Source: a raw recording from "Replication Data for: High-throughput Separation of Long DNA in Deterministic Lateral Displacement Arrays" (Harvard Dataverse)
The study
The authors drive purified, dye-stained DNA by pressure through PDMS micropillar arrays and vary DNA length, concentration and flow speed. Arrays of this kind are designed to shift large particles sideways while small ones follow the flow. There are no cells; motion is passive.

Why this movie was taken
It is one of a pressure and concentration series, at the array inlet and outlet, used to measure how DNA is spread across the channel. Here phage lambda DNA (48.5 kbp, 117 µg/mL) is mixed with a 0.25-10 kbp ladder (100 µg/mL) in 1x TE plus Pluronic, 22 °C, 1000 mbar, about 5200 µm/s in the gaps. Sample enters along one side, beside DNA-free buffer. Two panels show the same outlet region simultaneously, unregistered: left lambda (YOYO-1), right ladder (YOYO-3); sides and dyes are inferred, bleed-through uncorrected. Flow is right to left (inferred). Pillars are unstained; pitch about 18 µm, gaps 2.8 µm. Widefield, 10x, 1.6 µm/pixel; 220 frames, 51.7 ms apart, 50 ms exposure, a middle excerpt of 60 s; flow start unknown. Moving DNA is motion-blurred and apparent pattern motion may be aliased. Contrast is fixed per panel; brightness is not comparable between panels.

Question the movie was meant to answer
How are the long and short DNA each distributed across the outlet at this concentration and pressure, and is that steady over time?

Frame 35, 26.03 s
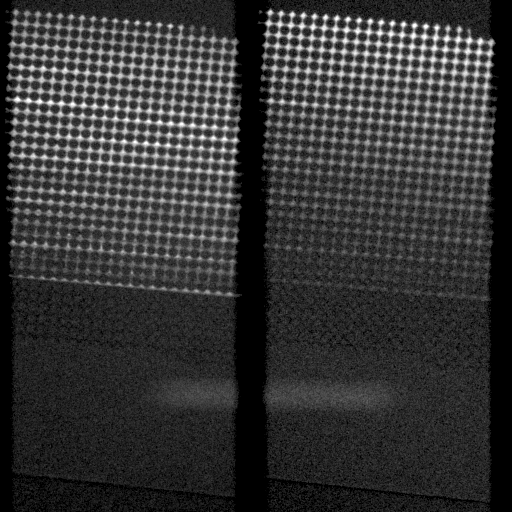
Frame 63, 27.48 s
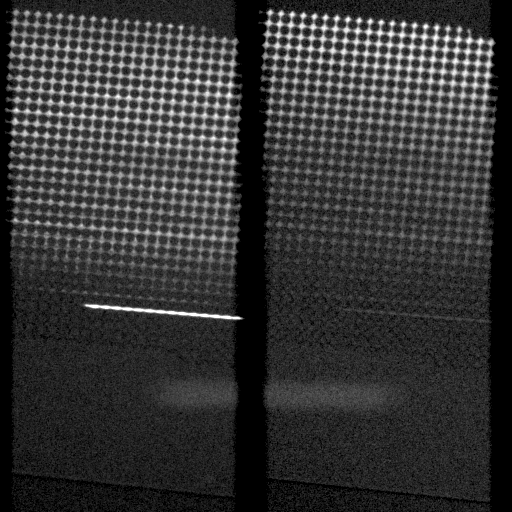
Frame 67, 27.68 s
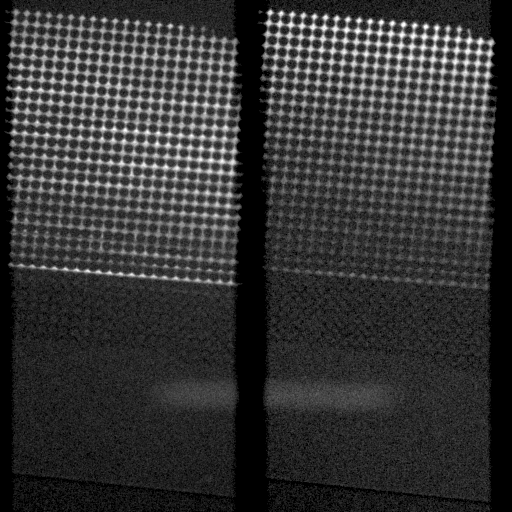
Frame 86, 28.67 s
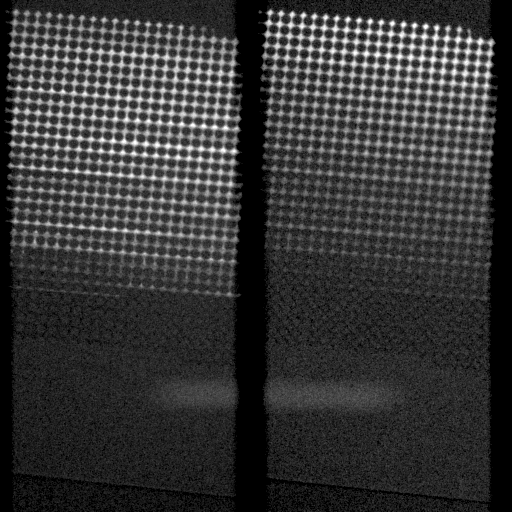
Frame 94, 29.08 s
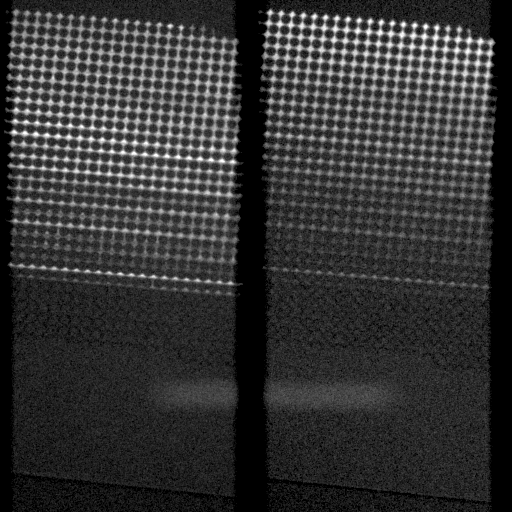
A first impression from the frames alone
Edge-lane dropouts recur quasi-regularly, roughly every 1.3-1.9 s. Seen: the sharp edge lane is lost or becomes diffuse near 25.20, 26.49, 28.15, 29.44, 30.74, 32.39, 34.25 and 35.55 s, and is strong between most of these (26.03, 27.17-27.68, 29.08, 31.25-31.36, 32.96, 33.94, 34.88-35.24 s). The intervals are about 1.3-1.9 s, more than ten view-transit times (about 0.1 s), so something upstream must hold the memory. A further diffuse moment at 27.48 s and a weakening near 33.2 s break strict regularity. Inference: the edge may have a preferred switching time set upstream, by an elastic wave, intermittent storage and release, or an oscillating feed. The notes describe pulses but no time scale. Only about eight cycles were sampled, from selected frames, so chance is possible.

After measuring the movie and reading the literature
One DNA edge lane flickers nearly once per second
In one 11-second clip, one of 26 lanes of concentrated virus DNA flowing between tiny pillars, the bright lane at the buffer side, fades and returns about every 1.15 seconds; three faster-flow movies flicker too but show no such beat.

What could not be run comes first: the other 49 s of this recording, a second 1000 mbar movie, the pressure log and DNA-free tracers were unavailable. Whether the beat persists, and its cause, are untested.

Concentrated phage DNA leaves this sorting array as bright lanes between pillar rows, beside DNA-free buffer. The first reader saw the outermost lanes fade and return every 1.3-1.9 s. The fading is real: the main edge lane varies by 45% of its mean, and 7 of 8 listed moments are in the lowest 15% of outer-lane signal. Total lambda and ladder signals are nearly steady (3.4% and 2.3%).

The interval is wrong. The reader had 47 of 220 frames. Thresholding every frame gives 14-16 dropouts about 0.75 s apart, as red noise would. A slower beat lies underneath in 1 of 26 lanes: about 10 cycles of 1.15 s, P = 0.010 over the movie's lanes and 0.024 over 103 lanes in four movies. Either half of the trace picks 1.14 s and predicts the other; the first half forecasts the second with r = 0.43, P = 0.007. The reader's list, with its two excluded moments restored, also averages 1.15 s.

Several measurements go against the beat: an untargeted peak test (P = 0.39), one of five windows (P = 0.076), the lightest smoothing (P = 0.10), the edge position (P = 0.90) and the neighbouring lanes (P = 0.21-0.55). The statistic was chosen after seeing the trace, and the excerpt holds almost exactly ten cycles. I give 0.6 that it is real within this clip and 0.35 that it persists.

The pattern crosses 278 um in about one frame, r = 0.96, so it was formed upstream. Only 2 of 25 neighbour pairs correlate above noise at any lag, which speaks against a pump, without excluding it.

Edge flicker appears in 3 of 4 other movies. The 10 mbar flow is too slow for a fair comparison. The beat appears in 0 of 3, fixed or flow-scaled, though an equally strong steady beat would have been found (power 0.98-1.00; 0.45-0.96 for a weaker one).

The source reports pulsing concentrated streams, attributed to entanglement and viscoelasticity, without a period in the text read. The nearest result opened is PMC10603618, a peak near 1 Hz in lambda DNA waves among triangular pillars. This is most likely another case of known elastic DNA pulsing; a persistent one-lane oscillator would be new.

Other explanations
1) Red-noise flicker with no preferred time. For: threshold mean interval equals the AR(1) null (0.75 s) and untargeted test P = 0.39. Against: comb and held-out forecast. About 0.4.
2) Pump or pressure rhythm. Against: no 0.87 Hz line in total DNA, ladder or ladder boundary, and other lanes lack it. Not excluded: no log, and pressures above 1 bar used a different manifold, so the other movies do not test it well. About 0.05.
3) Camera, lamp, focus, display. Against: background and totals lack the line and the signal shows a flow-speed lag. About 0.02.
4) Aliasing of a faster rhythm. The 50 ms exposure nearly fills each frame and suppresses components near the frame rate; dropouts span several frames. About 0.03.
5) Local store-and-release upstream (vortex, inlet corner, partial blockage) feeding one lane. For: one lane only. Untested; a subset of a true beat. About 0.2.
6) A fixed length along the flow (about 6 mm). Predicts 0.37, 0.30 and 0.23 s in faster movies: not found, with power 0.98-1.00 for 25% variance. About 0.05.

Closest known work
Nearest: PMC10603618 (opened in passages; same group). Same: lambda DNA in pillar arrays, concentration fluctuating in time, a distinct frequency peak near 1 Hz for one flow direction and none for the other. Differs: 400 ug/mL, triangular pillars, 36 um pitch, device-wide waves, no sheathed edge or single-lane rhythm in the passages read. The match to 0.87 Hz may be coincidence.
PMC9611613 (opened, source): same device and dataset; pulsing, unstable concentrated DNA streams at high speed. Differs: kymographs are of T4 DNA, 'millisecond' scale, no period.
PMC10893274 (opened in passages; same group): cyclic accumulation and shedding; frequency rises with flow rate; in sparse arrays shedding couples along the flow and not laterally, resembling the independent lanes here. Differs: 400 ug/mL, no DLD tilt or sheathed edge.
The group's original wave paper (reference 11 of PMC10893274) was not found and not read. PMC6412290 and PMC5430809 seen only as abstracts.
Left as new: a beat confined to one lane of 26 beside buffer, if it persists.

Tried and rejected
1.3-1.9 s interval: rejected, produced by excerpted frames and excluded events. Rhythm as a property of all edge lanes: rejected; summed bands show it (P at most 0.005) only because they contain lane 265, while lanes 254, 276 and 286 alone do not. Edge-position readout: no rhythm, P = 0.90. Fixed or flow-scaled period in other movies: not found. Common mode from pressure or lamp: not seen. Right panel as independent confirmation: rejected, r = 0.99 may be bleed-through. Ordered phase across lanes 221-265 at 0.87 Hz: amplitudes outside 265 are small, not claimed. ACF values at 0.62 s in the 10 mbar movie: shortest lag searched on a drifting trace, discarded. Isolated low P values elsewhere (3000 mbar summed lanes at 0.21 s, P = 0.020; lane 280 of the 230 ug/mL movie at 0.39 s, P = 0.018): expected among this many uncorrected tests.
Averaging and excerpting: each trace averages 215 px along the lane (about 1.2 frames of travel) and a 50 ms exposure, which smooth but cannot create a 22-frame beat. The 11.37 s excerpt holds almost exactly 10 cycles of 1.137 s, which flatters the spectral line; the other windows still give 1.14-1.22 s. A check stopped with an index error after its first results; the rest was rerun as a check.

